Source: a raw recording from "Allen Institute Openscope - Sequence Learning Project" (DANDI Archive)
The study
Head-fixed mice passively watched three 2 s greyscale natural movie clips (A, B, C) while a multi-plane two-photon microscope imaged four visual cortical areas at two depths each. Random-order sessions came before and after training sessions in the fixed order A-B-C. The project asks whether cortical neurons come to predict a learned sequence, and whether this is common to several areas.

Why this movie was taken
It is one excerpt of many, not chosen for what it shows. Awake male mouse 680787 (100 days old, Cux2-CreERT2;Camk2a-tTA;Ai93(TITL-GCaMP6f)) is in a training session with no earlier one on record, 37 min in, repeats 366-376 of 500. Field: lateromedial visual cortex (LM), 159 µm deep. GCaMP6f in upper-layer excitatory neurons brightens when a cell fires. Left: fluorescence, fixed contrast. Right: dF/F against each pixel's median in this clip, 0% (black) to +41% (white); flickering speckle is noise. Clip 0 to 59.26 s, 142 frames, each averaging 4 raw frames (about 0.4 s); 1.2 µm pixels; motion-corrected, cropped, shrunk and smoothed. Clips run back to back: C starts at 0.8 s, A at 2.8 s, B at 4.8 s, and so on every 2 s. Recorded running speed is 0 to 2 cm/s (3 s means).

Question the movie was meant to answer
Which cells in this field change in brightness, when, and does this relate to the clip being shown?

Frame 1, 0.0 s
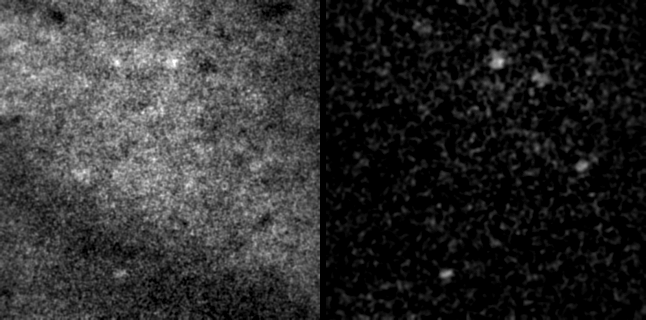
This is layer 2/3 of the lateromedial area, a higher visual area that receives strong input from primary visual cortex. Its excitatory neurons sit in a dense neuropil of dendrites and axons, whose GCaMP6f probably supplies most of the diffuse glow here. The broad dim zone toward the lower edge is probably the shadow of a surface vessel, and the small dark gaps are probably capillaries or unlabelled cells. When a neuron spikes, calcium enters and GCaMP6f brightens quickly, then fades over roughly a second, so each signal lags and outlasts its spikes. Upper-layer excitatory cells generally fire sparsely, each driven by particular features. The experiment asks whether, after hundreds of A-B-C repeats, firing still follows only the current image or also reflects what comes next.

The mouse is barely moving, and clip B is in its last second. The population is mostly quiet: four compact, roughly soma-sized spots stand above their own medians, two in the upper field, one further down on the right and one in the dim lower zone. Other bright spots in the raw fluorescence have no matching dF/F rise, so they are probably steadily bright cells or processes. These four may be responding to B, or carrying calcium over from earlier; one frame cannot separate these from spontaneous firing.

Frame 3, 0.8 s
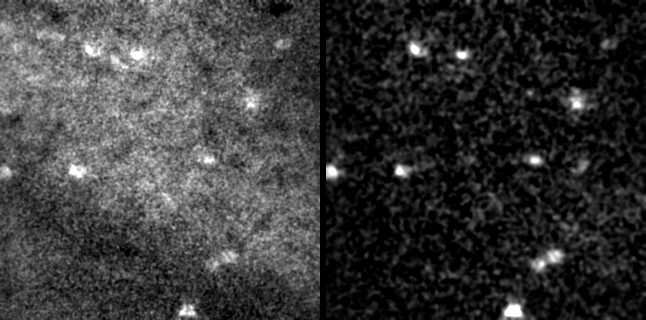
The population moves from near silence to a burst of firing in scattered cells as clip B gives way to C. Nine somata now stand clearly above their medians, while the neuropil between them rises by only about 2%, so this is sparse firing in selected neurons rather than a field-wide brightening.

Not all of them follow C. The left-middle cell and one of the lower pair were already up at 0.4 s, so they fired late in B. The right-hand cell, faint at first, peaked then and has already lost more than half its signal, as expected of GCaMP6f after a short burst. Two upper cells, the pair's other member, a central cell, one to the upper right, and two at the left and bottom edges rise clearly only now. Their rise fits a response to C's abrupt onset, but B's last frames, anticipation or chance could explain it; later B-to-C switches will test this.

One correction: the left-middle spot I read as probably steadily bright seems to be a cell that fires.

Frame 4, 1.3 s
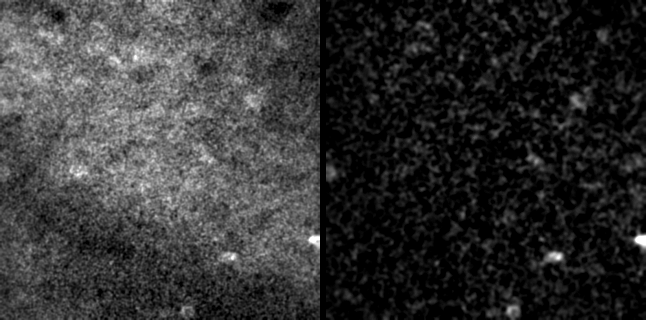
The burst ends almost as fast as it began. Half a second into C, the two upper cells, the left-middle cell and one member of the lower pair are back near their medians, while the upper-right, central, left-edge and bottom cells keep only a faint remainder. A fall this quick, near the limit of GCaMP6f decay, suggests a few spikes around the B-to-C switch rather than firing sustained by C's images. Rapid adaptation or local inhibition could end such firing, but neither is visible here.

The other member of the lower pair stays bright, so it probably kept firing or fired again. A new cell at the right edge, dark at 0.8 s, is now the strongest signal; it may prefer a later moment of C, though one event could be spontaneous.

The bottom cell's fading signal forms a ring, as expected of a soma whose nucleus excludes GCaMP6f. The left-middle cell remains bright in raw fluorescence, so it has a high resting signal and also fires.

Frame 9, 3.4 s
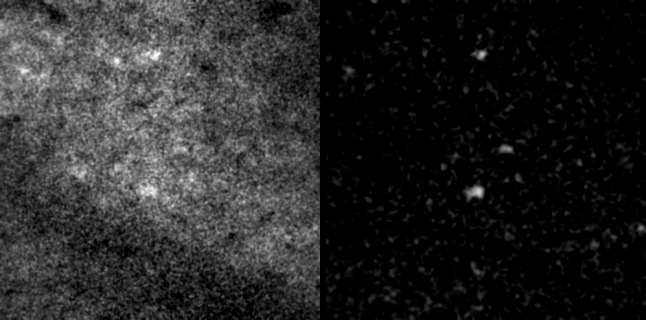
Different neurons take turns firing through the rest of C and into A, with only a few active at once and no matching rise in the neuropil. The last active member of the lower pair is nearly gone by 1.7 s, and the right-edge cell by 2.1 s, when a lower-left corner cell flares and then fades. An upper cell turns on strongly at 2.5 s, near the end of C, stays bright at 2.9 s and fades by 3.4 s, so it probably fired more than once. Because its rise seems to precede A, it could follow C's last images or anticipate A; one pass cannot decide.

After A begins, a central cell and a right-hand cell appear at 2.9 s, and a cell below the centre at 3.4 s. These differ from the main B-to-C responders, and fewer cells join. The earlier burst was therefore probably not a generic reaction to any clip change, though one switch of each kind is weak evidence.

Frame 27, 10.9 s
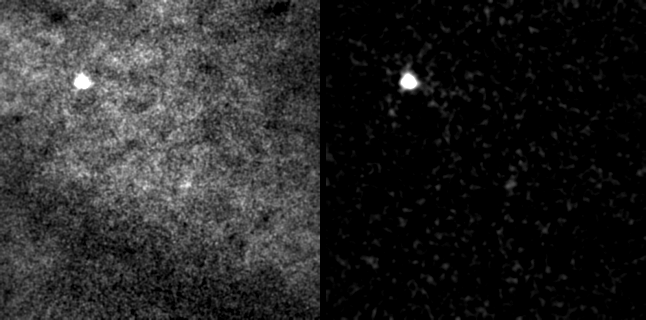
Several cells of the first A fire again in the second A, in the same order, so part of this sparse activity is locked to the movie. At 3.8 s, 1.0 s into the first A, a cell just right of the one below the centre reaches the display limit, with a cell midway up the right edge and one lower and further in; a lower-left cell follows at 4.2-4.6 s. In B only single cells fire: one in the dim lower zone (5.9 s) and the right-hand cell already active in the previous B (6.3 s).

In the second C the opening nine-cell burst does not return, but the low right-edge cell of the first C does, from 7.1 to 8.0 s. At 8.8 s, as A starts, the upper cell that fired late in the first C is again at the limit; C's last images, A's onset or anticipation would look alike.

The second A then replays: the central cell (9.2 s), the below-centre cell with faint streaks that may be its dendrites (9.7 s), the two right-hand cells (10.1 s) and the lower-left cell (10.5 s). Neurons tuned to successive images of A would fire in this order. As B begins, an upper-left cell exceeds the +41% display limit; it was quiet at the previous A-to-B switch, so it may be spontaneous.

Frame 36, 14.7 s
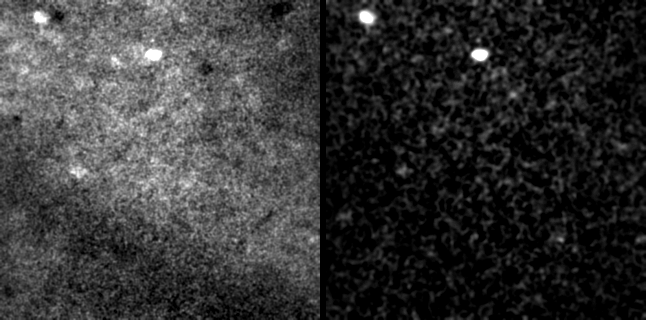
The population goes nearly silent through most of B, then C recruits a familiar cell. The upper-left cell is almost back to baseline at 11.8 s, so its burst was not sustained by B. At 12.6 s, late in B, a separate cell just beside it fires, as it did weakly late in the previous B; neighbours in mouse visual cortex can be active at different times.

At 13.4 s, 0.6 s into C, the low right-edge cell is strongest, fading by 14.3 s, with a weaker left-of-centre cell at its start. It has now fired at the same position about half a second into all three Cs, and in no A or B, so it is probably driven by C's early images. A lower-left cell follows at 14.3 s.

At 14.7 s, around the switch to A, an upper cell and an upper-left corner cell flare, although the upper field was still quiet at 14.3 s. The upper cell is the one that fired at 2.5 and 8.8 s, so it has marked all three C-to-A switches, and the corner cell was weakly up at the first two. C's last images, A's first ones or anticipation of A would look the same here.

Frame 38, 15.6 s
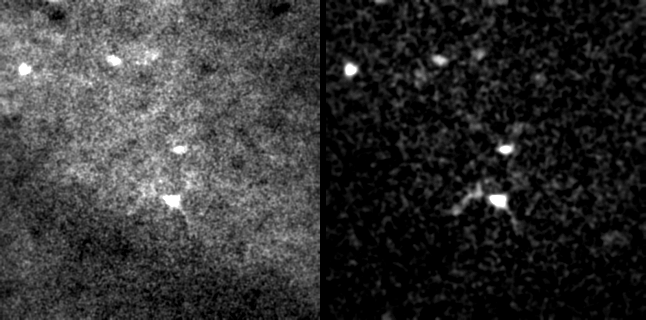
Clip A brings a handoff between cells, in the order seen in both earlier As. The upper-left corner cell is fading by 15.1 s and its upper partner by 15.6 s. The central cell peaks at 15.1 s and then declines. A cell just below it, faint at 15.1 s, gives way to its neighbour, the below-centre cell, which is the strongest signal by 15.6 s, 0.8 s into A. A left-edge cell and another upper cell also come up.

The below-centre cell probably fired a burst: thin processes light up beside it, one continuous with its soma, as expected if back-propagating spikes carry calcium into its dendrites. The branch on its other side runs across the faint neighbour, so part of that light may belong to other cells. The central and below-centre cells have now fired at the same positions and the same moments in all three As, so both are probably driven by successive images of A, just as the low right-edge cell is linked to C. Because the below-centre rise follows A's onset by more than half a second, it needs no anticipation.

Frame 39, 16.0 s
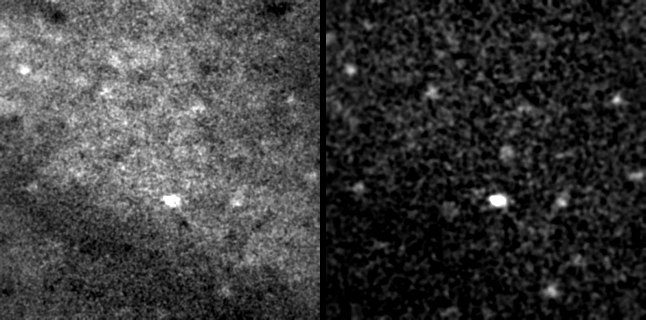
The handoff within A narrows to one strongly active neuron. At 1.2 s into A, the below-centre cell is still at the display limit while the other strong cells drop: the central cell leaves only a faint disc, the upper cell is gone and the left-edge cell is weaker. Because GCaMP6f can fall this far in about 0.4 s after a few spikes, the below-centre cell probably fired a larger burst or is still firing, though clipping hides whether its signal has begun to decline.

Its neighbouring processes have almost vanished while the soma stays bright. If they are its dendrites, this fits what is known of thin processes, whose high surface-to-volume ratio lets them clear calcium faster than the soma.

About seven scattered cells rise weakly to moderately, perhaps with only a few spikes each, mostly in the right half. One is the cell midway up the right edge, which was also active 1.0-1.3 s into both earlier As, so it joins A's sequence. It lies about 75 µm from the low right-edge C cell, whose selectivity is therefore untouched.

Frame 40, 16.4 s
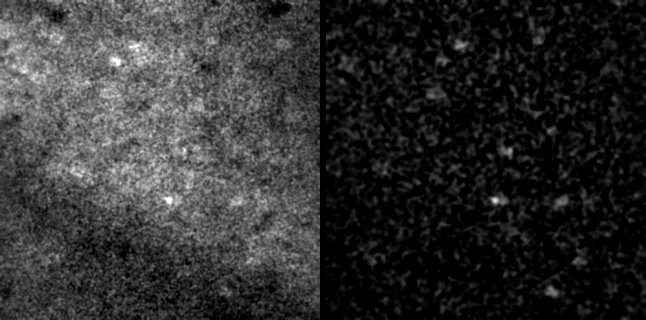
The neurons active in A quieten together, and the population moves back toward its sparse resting state 1.6 s into the clip. The below-centre cell falls from the display limit to a modest signal, so its strong firing has probably ended, well before B begins. What remains is a compact bright spot with a dimmer patch beside it. These may be two touching neurons, or one unevenly fading soma; if two, the A-linked activity in this region may not belong to a single cell.

Most of the weak signals at 16.0 s were brief: the upper-left, upper-right, left-edge and right-edge cells have vanished. The central, right-hand and bottom cells persist faintly, while two upper cells rise slightly, too weakly to call anticipation of B.

The diffuse signal between cells also drops. Neuropil activity may have declined with the somata, although a small focus shift could dim cells and background together.

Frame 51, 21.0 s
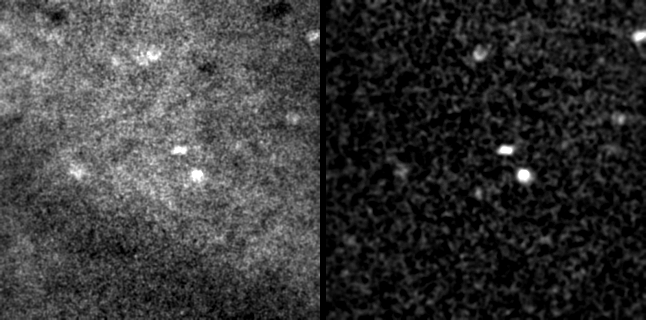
A burst forms around the C-to-A switch after C's own onset briefly recruits a few cells. In B only single neurons fire strongly: a lower-right cell at 17.2 s, then one in the dim lower zone at 18.1 s, still bright at 18.5 s and also active midway through two earlier Bs. At 18.9 s, as C begins, four right-hand cells rise, three of them at positions from the 0.8 s burst, so that burst recurs in part here after failing at two C onsets. By 19.3 s nearly all are dark. The low right-edge cell stays off through this C, so its response is not obligatory; at 20.2 s the whole field is quiet.

At 20.6 s, close to the switch, a neuron right of the central cell flares. By 21.0 s, 0.2 s into A, the central cell above it and one at the upper-right edge also fire strongly, with weaker upper and right-hand cells. The central cell has now fired early in all four As, which makes it the best A-onset cell. The below-centre cell peaked later in earlier As, so its absence now is not evidence against it. The diffuse signal rises by about 3%, perhaps from shared input or a small focus shift. A's opening could drive most of this; the neuron that led it may instead follow C's end.

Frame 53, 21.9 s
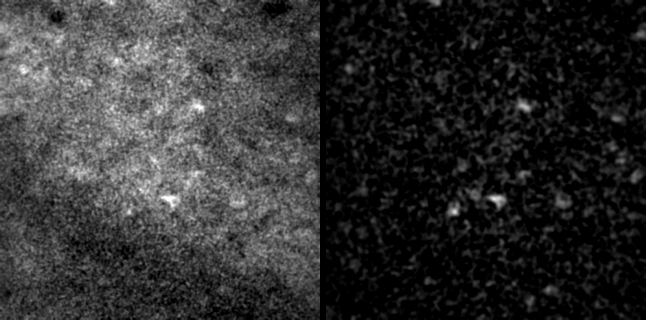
The burst at A's opening dies away and activity passes to other neurons, as in the three earlier As. The two central cells are already falling at 21.4 s; by 21.9 s, 1.1 s into A, the upper is gone and the lower nearly so. The upper-right-edge cell stays close to the display limit until 21.4 s before dropping, so it probably fired longer.

Below the centre, the cell that was faint at 15.1 s is weakly up at 21.0 s, brightens at 21.4 s and fades. Two neighbours on either side of it rise by 21.9 s. The brighter one sits exactly where the below-centre cell fired in the earlier As, and it tapers as if a dendrite were leaving its soma. Activity has now moved from the central to the below-centre cells in all four As, at fixed positions and similar delays, which strengthens a link to A's images, with no need for anticipation. The below-centre response is weaker than last time, so its size varies, and at least three close neighbours take part, each at its own moment.

A cell above the centre also rises moderately, as it did weakly at the same moment of the previous A.

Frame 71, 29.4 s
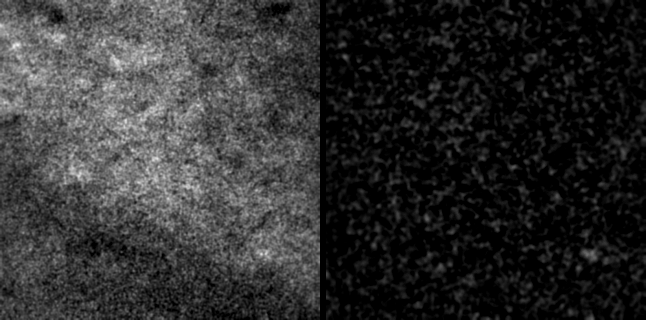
The population returns to near silence as A ends, then the C cell and the A-onset cells each fire again in their own clip. The A cells are dark by 23.1 s, 0.3 s into B, and B is still nearly silent at 24.4 s.

At 25.2-25.6 s, 0.4-0.8 s into C, the low right-edge cell is at the limit, with weaker upper and lower-left corner cells. It has now fired in four of five Cs at the same position and in no A or B, so it is probably C-driven though not on every pass. The lower-left corner cell goes on to peak 1.2 s into C, as it did in the first C.

At 26.9 s the cell right of the central one, which led the previous A burst, is at the limit, only about 0.1 s into A. Its spikes probably began around the switch or late in C, but frame averaging prevents calling this anticipation. The central cell is faint then and brightens by 27.3 s, so it has fired in all five As, although no below-centre or right-edge cells follow this time. By 28.2 s only a bottom cell is faintly up, at the site and moment of A where one was weakly active at 16.0 and 21.9 s, so it may follow later A images.

At 29.4 s, early in B, a faint lower-right cell is up, at a different site from the one active at 17.2 s.

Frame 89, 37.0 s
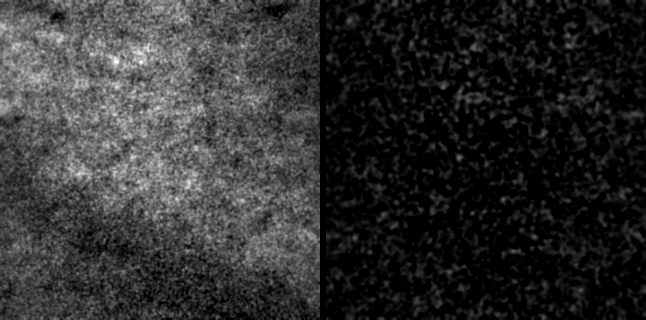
A group of neurons fires around A's onset and hands over to others within the clip, a close repeat of earlier As. Late in B (30.7 s) an upper-left cell is active, at the site that fired in A at 15.6 s, so it is not tied to B. C stays silent, the second C without the low right-edge cell. At 32.8 s, at the switch, the cell right of the central one is bright, with weaker left-middle and upper cells. At 33.2 s, 0.4 s into A, the central cell reaches the display limit, an upper-right-edge cell is bright and two right-hand cells are moderate, much as at 21.0 s. By 33.6 s the below-centre cell and its lower-left neighbour are up, and at 34.0 s the mid-right-edge cell. Successive images of A probably drive these cells in turn, with no need for anticipation, although C's final images could recruit the earliest ones.

By 34.5 s, late in A, the group is dark, and a weak spot low on the right is a neighbour of the C cell rather than the cell itself. In mid-B a right-hand cell (35.7 s) and the dim-zone cell (36.1 s) fire, both at sites active midway through earlier Bs, so B may have weak preferred cells too. At 37.0 s, 0.2 s into C, no cell stands out.

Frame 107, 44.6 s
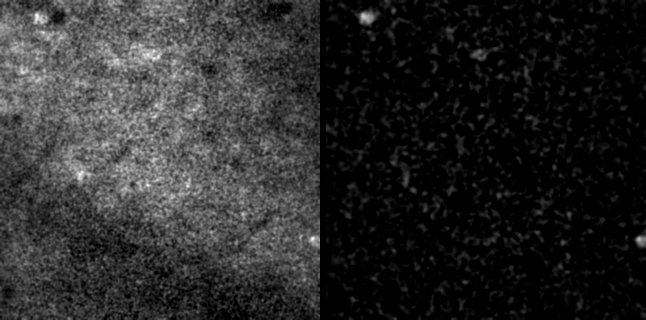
The neuron low on the right edge fires in two more Cs and is now clearly C-linked. It is quiet 0.2 s into C (37.0 s), at the display limit by 0.6 s (37.4 s) and still up at 38.7 s, then dark through A and B. In the next C it reaches the limit at 0.5 s (43.3 s), fades, and is up again at 1.8 s (44.6 s), so it probably fired again. That makes six of eight Cs, starting 0.3-0.6 s in, and no A or B. The two silent Cs show that its response is unreliable, not that its preference is weak.

The intervening A repeats the usual order at lower strength. The upper cell fires at the switch (38.7 s), the central cell at 39.1 s, a below-centre neighbour at 39.5 s and the mid-right-edge cell with two others at 39.9 s. In mid-B (42.0 s) a neuron fires strongly about 35 µm from the A-onset cell, so that cell's selectivity is intact; the dim-zone cell is faintly up too. At 44.6 s the upper-left corner cell fires with a weak upper one. A has not started, but C's last images explain this as well as anticipation.

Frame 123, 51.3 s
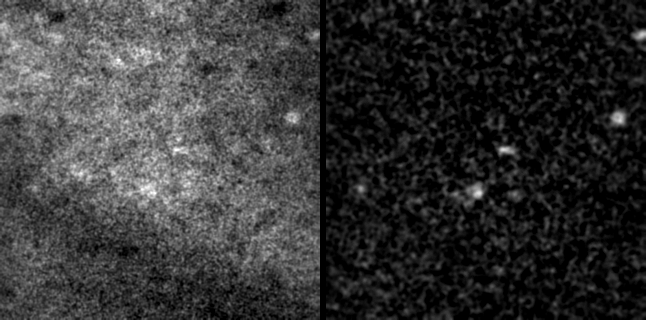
A's opening recruits the same few cells twice, on either side of a quiet B and C. At 45.0 s, 0.2 s into A, the upper-left corner cell, the upper cell and the central cell are all at the display limit; the mid-right-edge cell follows at 45.8 s and the lower-left cell at 46.2 s, both at their usual moments. B is almost silent. In C the low right-edge cell is only weakly up at 49.6 s, and no B-to-C burst appears.

The corner and upper cells fire again at the next switch (50.9 s). At 51.3 s, 0.5 s into A, the central cell, a cell below it, a right-hand cell and the upper-right-edge cell fire strongly. The one below sits at the left-hand below-centre site, not where the lower cell fired at 21.0 and 33.2 s, so group membership varies. The central cell has now fired in all nine As within about 0.5 s of onset, and the upper cell at all nine C-to-A switches, sometimes weakly. The simplest reading is that A's first images drive the central cell, while the upper cell's firing straddles the switch and could equally follow C's end. Diffuse signal rises by about 2-3% with the group, but it also rose during B, so it need not reflect their firing.

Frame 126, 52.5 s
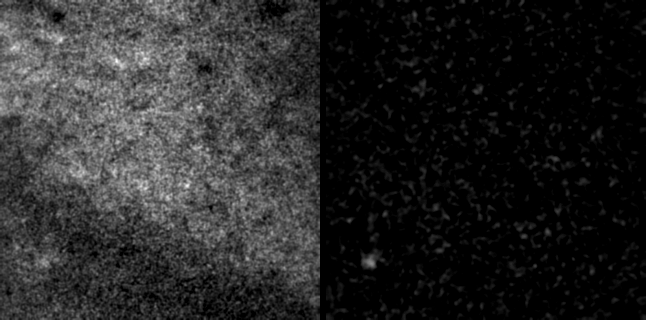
The burst at A's opening ends within about 0.8 s, much as after the earlier ones, so these cells probably fired briefly rather than throughout the clip. The upper-right-edge and central signals are almost gone 0.9 s into A. The right-hand cell, whose ring at 51.3 s marks a soma with a GCaMP-free nucleus, is almost gone too. Below the centre, a compact spot outlasts the dimmer patch beside it, then disappears by 1.3 s; the two may be touching structures.

The main below-centre cell and the mid-right-edge cell do not take over this time, so those later steps are less reliable than the central cell's onset response. A barely visible bottom spot appears at 1.3 s, at the site that was weakly active at this moment of several earlier As.

At 52.5 s, 1.7 s into A, a single lower-left cell in the dim zone fires moderately. It is the cell that fired late in the first, second and previous As, and the lower-left cell seen in C at 14.3 s was a different one. It may therefore follow A's final images, though anticipation of B would look the same.

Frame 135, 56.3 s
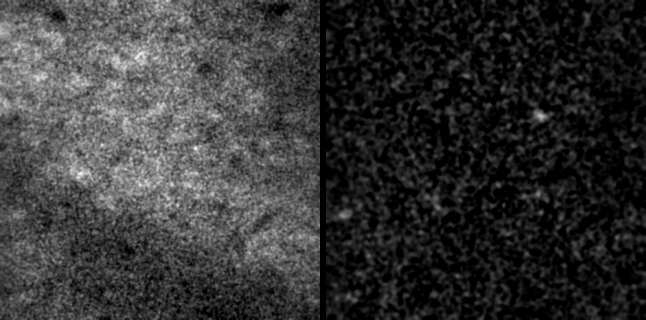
The population stays sparse through B and into C, with different single neurons firing briefly. The lower-left cell is dark by 53.0 s, 0.2 s into B, so its late-A firing was short, and the field is still silent at 53.8 s.

Late in B (54.6 s), a cell at the upper-left edge, an upper cell and a right-hand cell rise moderately. The upper-left one is not at the position of the cells active late in B at 12.6 or 30.7 s, so there is no sign of a shared response to B's last images. By 55.1 s, 0.3 s into C, these have faded and two other right-hand cells are weakly up, far from the opening burst; they too are gone by 55.5 s. The low right-edge cell is silent in this C. Over ten Cs it fired clearly in six, weakly in one and not in three, so it prefers C but does not respond on every pass.

At 56.3 s, 0.5 s before A, an upper right-hand cell fires moderately, with a weak spot near the left edge at the site and moment of C seen at 14.3 s. The A-onset cells are not up, so this offers no sign of group-wide anticipation. Diffuse signal rises by almost 3% with few somata active, possibly from a focus shift.

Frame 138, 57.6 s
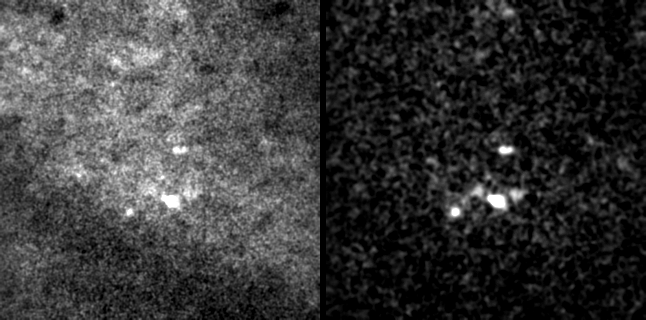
Activity passes between cells across the C-to-A switch, as it has on every pass, though rarely this strongly. At 56.7 s, about 0.1 s before A, the upper cell reaches the display limit and the upper-left corner cell, a left-edge cell and the left-middle cell also rise. The upper cell has now fired between 0.3 s before and 0.3 s after all ten switches, sometimes weakly, and the corner cell joined at seven of them. These cells clearly prefer this moment, but in a fixed sequence C's final images, A's first images and anticipation of A look alike.

At 57.2 s, 0.4 s into A, the central cell is at the limit, completing ten As out of ten. By 57.6 s it is falling, while the below-centre cell with two weaker flanking patches and a compact spot nearby flares. The central-then-below-centre order therefore recurs, variable in strength, probably following successive images of A. One patch was already faintly up at 57.2 s, and it and the compact spot have fired on their own in earlier As, so both are separate neighbours. The upper-right-edge cell barely joins, so group membership varies.

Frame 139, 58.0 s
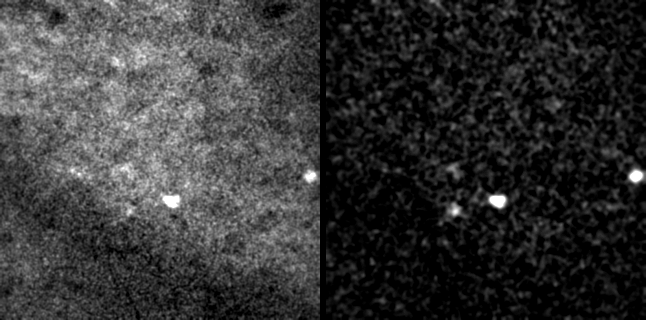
A's second step again narrows to one dominant below-centre neuron, as at the same moment of A at 16.0 s. At 1.2 s into A the central cell has returned to baseline, while the below-centre cell stays at the display limit, so it probably fired a larger burst or is still firing. Its bright area shrinks slightly, hinting that calcium is starting to clear, though clipping hides the peak. The two flanking patches have nearly vanished and the compact spot to its lower left has faded. One patch and the spot are neighbours that have fired separately before, so their faster loss probably reflects weaker firing; only the other patch remains a candidate dendrite.

The mid-right-edge neuron, dark at 57.6 s, jumps to the display limit, implying a strong burst within about 0.4 s. It has now risen 0.8-1.2 s into eight of ten As, usually more weakly, so it probably prefers A's middle images. It lies well above the C-linked right-edge cell, so it does not weaken that cell's selectivity.

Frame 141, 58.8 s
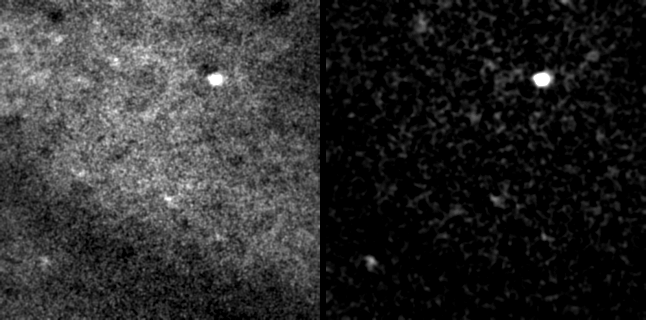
The population passes through the last step of A to the A-to-B switch, again with only one or two neurons firing strongly at a time. The right-edge cell is almost gone by 58.4 s, so its burst was brief. The below-centre cell fades more slowly, still bright at 58.4 s but nearly at baseline by 58.8 s, consistent with a larger or longer burst.

The lower-left cell flares at 58.4 s, 1.6 s into A, then drops. It is the same cell that fired 1.3-1.8 s into the first, second, eighth and ninth As, which makes it a candidate for A's final images on about half the passes, although anticipation of B would look the same.

An upper right-hand cell, already bright at 58.4 s with a fainter neighbour, alone jumps to the display limit around the switch. Its first spikes therefore preceded B, but B's opening could have added to the burst. It was weakly active in B at 0.0 s and at none of the earlier A-to-B switches, so this event may be spontaneous and is not evidence of prediction.

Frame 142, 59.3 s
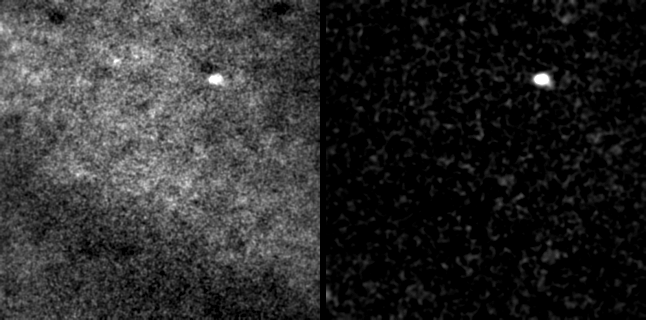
The population falls silent 0.4 s into B, except for the upper right-hand cell. That cell is still at the display limit about 0.4 s after its jump, although a few-spike signal can nearly vanish in that time here. It therefore probably fired a large burst or kept firing into B; clipping hides its peak, but its bright core shrinks, hinting that calcium is starting to clear. A dim extension now shows at its lower right, perhaps a proximal dendrite or a touching neighbour. The lower-left cell and the below-centre remnant have returned to baseline, so their late-A activity did not carry into B.

Over the excerpt, single cells were tied to particular moments of the cycle. The central cell fired just after A's onset in all ten passes, the upper cell at all ten C-to-A switches, the mid-right-edge cell in eight As and the low right-edge cell in seven Cs, once weakly. Below-centre and lower-left cells joined later in A on many passes. B drew weaker, less reliable cells. Most of this follows the images without requiring prediction. For cells that fire at the C-to-A switch, a fixed order cannot separate anticipation from a response to C's last images.

